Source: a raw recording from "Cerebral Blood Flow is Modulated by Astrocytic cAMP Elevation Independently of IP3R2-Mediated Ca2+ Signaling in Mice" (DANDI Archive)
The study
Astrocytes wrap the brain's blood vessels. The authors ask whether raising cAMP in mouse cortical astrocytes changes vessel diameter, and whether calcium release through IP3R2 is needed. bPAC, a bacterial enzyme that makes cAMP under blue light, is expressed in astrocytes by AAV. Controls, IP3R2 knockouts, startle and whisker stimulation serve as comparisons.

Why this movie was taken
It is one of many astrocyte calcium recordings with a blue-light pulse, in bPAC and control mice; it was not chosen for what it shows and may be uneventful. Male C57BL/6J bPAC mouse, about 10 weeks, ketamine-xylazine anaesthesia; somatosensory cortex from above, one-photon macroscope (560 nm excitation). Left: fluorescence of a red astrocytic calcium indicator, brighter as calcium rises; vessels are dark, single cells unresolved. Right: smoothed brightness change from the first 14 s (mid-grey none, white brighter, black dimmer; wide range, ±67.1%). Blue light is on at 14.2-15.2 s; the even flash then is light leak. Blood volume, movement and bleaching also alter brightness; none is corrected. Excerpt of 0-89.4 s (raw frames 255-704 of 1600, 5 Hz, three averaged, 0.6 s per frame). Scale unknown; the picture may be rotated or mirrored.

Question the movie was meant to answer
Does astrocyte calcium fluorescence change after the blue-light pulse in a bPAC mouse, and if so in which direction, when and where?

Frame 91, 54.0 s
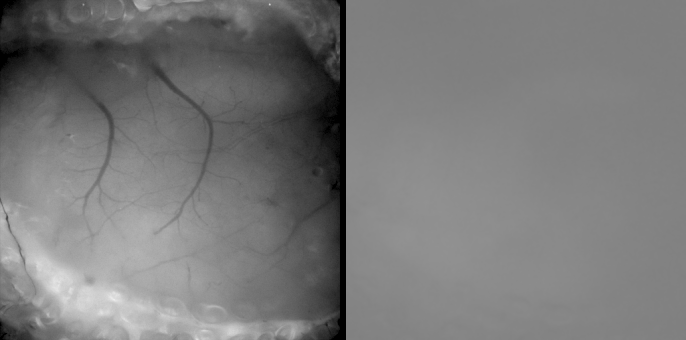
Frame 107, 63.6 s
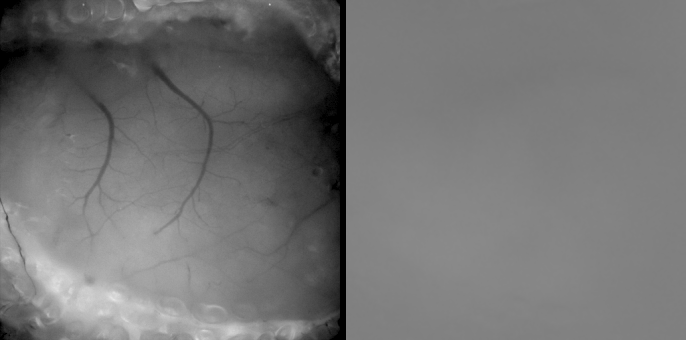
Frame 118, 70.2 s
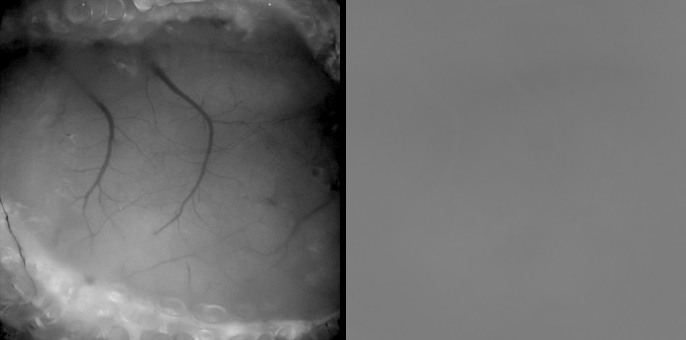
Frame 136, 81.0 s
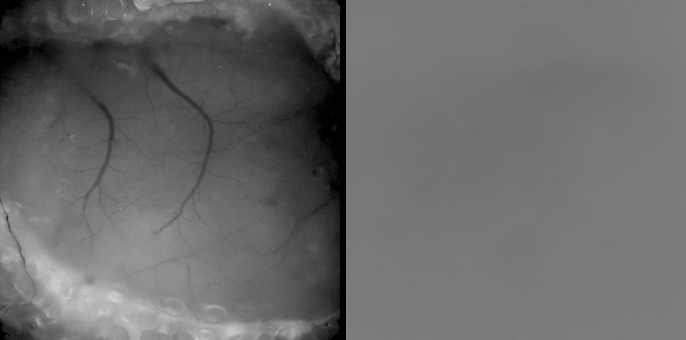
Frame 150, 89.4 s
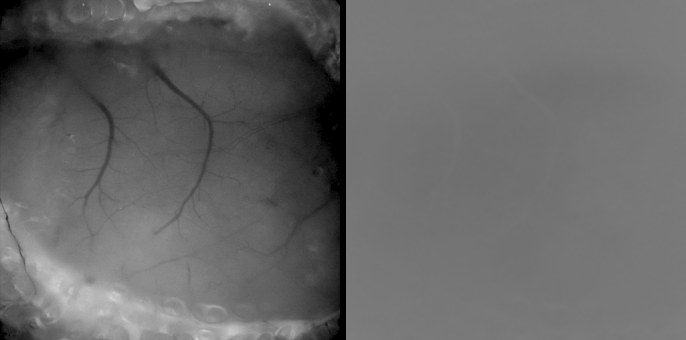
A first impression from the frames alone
The late below-baseline dip is deepest in much of the tissue that rose earliest and most. Seen: from about 70 s the change map shows a darker elongated area close to where the bright patch stood at 15.6-17.4 s, and a second dark area around the smaller vessel and centre, where the peak was highest. Both reach about 7-8% below baseline, against about 3.5% at the margins, and the vessel courses dim less than the tissue. The notes treat the dip regionally but do not make this match to the early rise. Inference: uniform lamp drift would not copy the response map. The dip should scale with indicator or bPAC content, so candidates are a true calcium undershoot (depleted stores, stronger extrusion), extra bleaching or a dark state of the calcium-bound indicator, or capillary blood added where astrocytes responded.

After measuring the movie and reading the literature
Cortex that brightened most later dims most
After a brief blue-light pulse, the parts of a mouse's cortex whose astrocyte calcium signal brightened most ended the recording furthest below their starting brightness in four of five recordings from two brain areas, but a real fall in calcium was not separated from bleaching or added blood.

The decisive tests, a calcium-insensitive red channel, reflectance and later frames, are not available, so the cause is untested. What is seen is firmer. In this movie tissue rises about 55% and ends about 6% below its start, reaching 8% in the upper patch and centre and 4% at the margins. Peak and final dip correlate at -0.90, a match that survives margin subtraction, a fine-texture test, unclipped frames and separate baseline windows. Lateral movement is negligible.

Two parts of the reader's wording fail. The match is not present at frame 107: r is -0.02 at 64-67 s and reaches -0.82 only at 81-89 s. Early rise adds nothing beyond amplitude. The paler vessels are nearly trivial.

The match occurs in four of five bPAC movies. Those five are two fields filmed repeatedly, so only two independent fields support it. It is absent in the 3 s pulse movie, where the correlation is still drifting from positive towards zero when the excerpt ends. The single control has no rise, yet dims by 2.3% with a field-centred map that partly resembles other movies' peak maps. A shared map is therefore partly a matter of where indicator light comes from.

Is the dip larger than ordinary dimming? Against the control, the most responsive third shows an extra 4.9% here and 7.6% in rec_16130042, but only 0.4-1.3% in the other three. Pre-pulse extrapolation is a poor guide, because it over-predicts the control about twofold and ranks the weak movies differently. Both large-dip recordings also began 1.6 times brighter than their same-field partners, at equal light leak, so response size is confounded with illumination, indicator state or resting calcium. The fall continues faster than before the pulse, and excess emission was only about 10% of baseline; both weigh against ordinary emission-driven bleaching, but not against a slow dark state. A steep drop near 66-71 s proved no more distinctive than in other movies and is not used. Blood is not excluded.

My reading is that general dimming and, after strong responses, a response-linked loss share one map set by responding indicator. Calcium below its starting level is one candidate, about 0.3, including a return from a raised start.

The nearest paper opened, PMC12440239, discusses store depletion after longer astrocyte stimulation, without such a map in the passages read. The source paper was unreachable and the record does not mention the dip. What is left as new is the per-pixel rise-to-dip match, in two fields.

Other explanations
Shares overlap because causes can coexist.
1. Bleaching or drift alone, weighted by indicator content and perhaps faster in the brighter recordings: about 0.3. For: control dims with a field-centred map; brighter baselines accompany the big dips in both fields; weak movies show little excess over control. Against: late rate in main and rec_16130042 is several times their pre-pulse rate.
2. Calcium-dependent bleaching or slow dark state: about 0.15. For: would copy the peak. Against: excess emission only about 9.8% of baseline emission in main, and steep loss continues long after the peak. Instant blue photoswitching is disfavoured by the control's return to +0.7% after the pulse, if it carries the same indicator.
3. Added blood absorption: about 0.2. For: the study is about dilation. Against: vessels dim no more than neighbouring tissue, and equivalent width hardly changes in main (1.02 to 1.01). But in rec_16130042 width rises 1.45 to 1.50-1.51 and in the control 1.11 to 1.17, the method was not validated on a known dilation, and capillaries are invisible.
4. Calcium below its starting level (true undershoot, or return from a raised start): about 0.3. For: response scaling and ongoing fall. Against: no direct evidence; brighter starts suggest a raised baseline is possible.
5. Movement or focus: <0.05; lateral shift <=0.03 px, defocus not measured.
6. Slow positive tail plus negative part: explains why the map flips late and why the 3 s movie has not flipped. Adding the 32-44 s plateau restores a negative peak coefficient there (-1.13) but R2 is only 0.23.

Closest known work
Nearest opened: PMC12440239 (passages), astrocyte ChR2 stimulation, which mentions ER-store and pump depletion as a possible cause of reduced spiking after longer stimulation. Same: the idea of a use-dependent fall. Differs: ChR2, and no below-baseline map in the passages read. Left as new: only the per-pixel match between rise and later dip in bPAC cortex.
PMC12119086 (opened, passages): haemodynamic occlusion in GFP imaging is spatially heterogeneous and often as large as sensor signals. Same: a non-calcium route to a regional dip. Differs: neurons, no preceding calcium rise.
PMC4468581 (opened, passages): astrocyte ChR2 light raises cortical flow; no calcium fluorescence.
PMC6181368 (opened, passages): through-skull jRGECO1a is expected to be less affected by haemoglobin; relevant only if this indicator is similar.
PMC10487464 (opened, passages; Opto-Gq astrocytes and flow) and PMC6981284 (opened, search words gave no match): no undershoot map found.
PMC12554215 (not opened): red-light adenylyl cyclase in cortical astrocytes.

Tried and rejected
Clipping as cause: rejected with unclipped frames. Shared baseline frames: rejected with different baseline windows. Smooth geometry alone: reduced, not removed, though the control map shows it contributes. Panel processing: left- and right-panel late maps agree at r 1.00. Could projection, averaging or excerpting make it? Three-frame averaging and smoothing cannot make a 75 s trend or the match. One-photon depth and scatter mixing does impose the common indicator-fraction map. Excerpting at 89.4 s fixes which moment is called the dip and hides any recovery, and probably affects rec_16130119. Onset time as driver: rejected. The 66-71 s drop as special evidence: withdrawn. Phase correlation: discarded for exact zeros, replaced with a tested gradient method. Lamp power alone as the cause of the brighter start: neither shown nor excluded (tissue 1.63x, margins 1.35-1.42x).

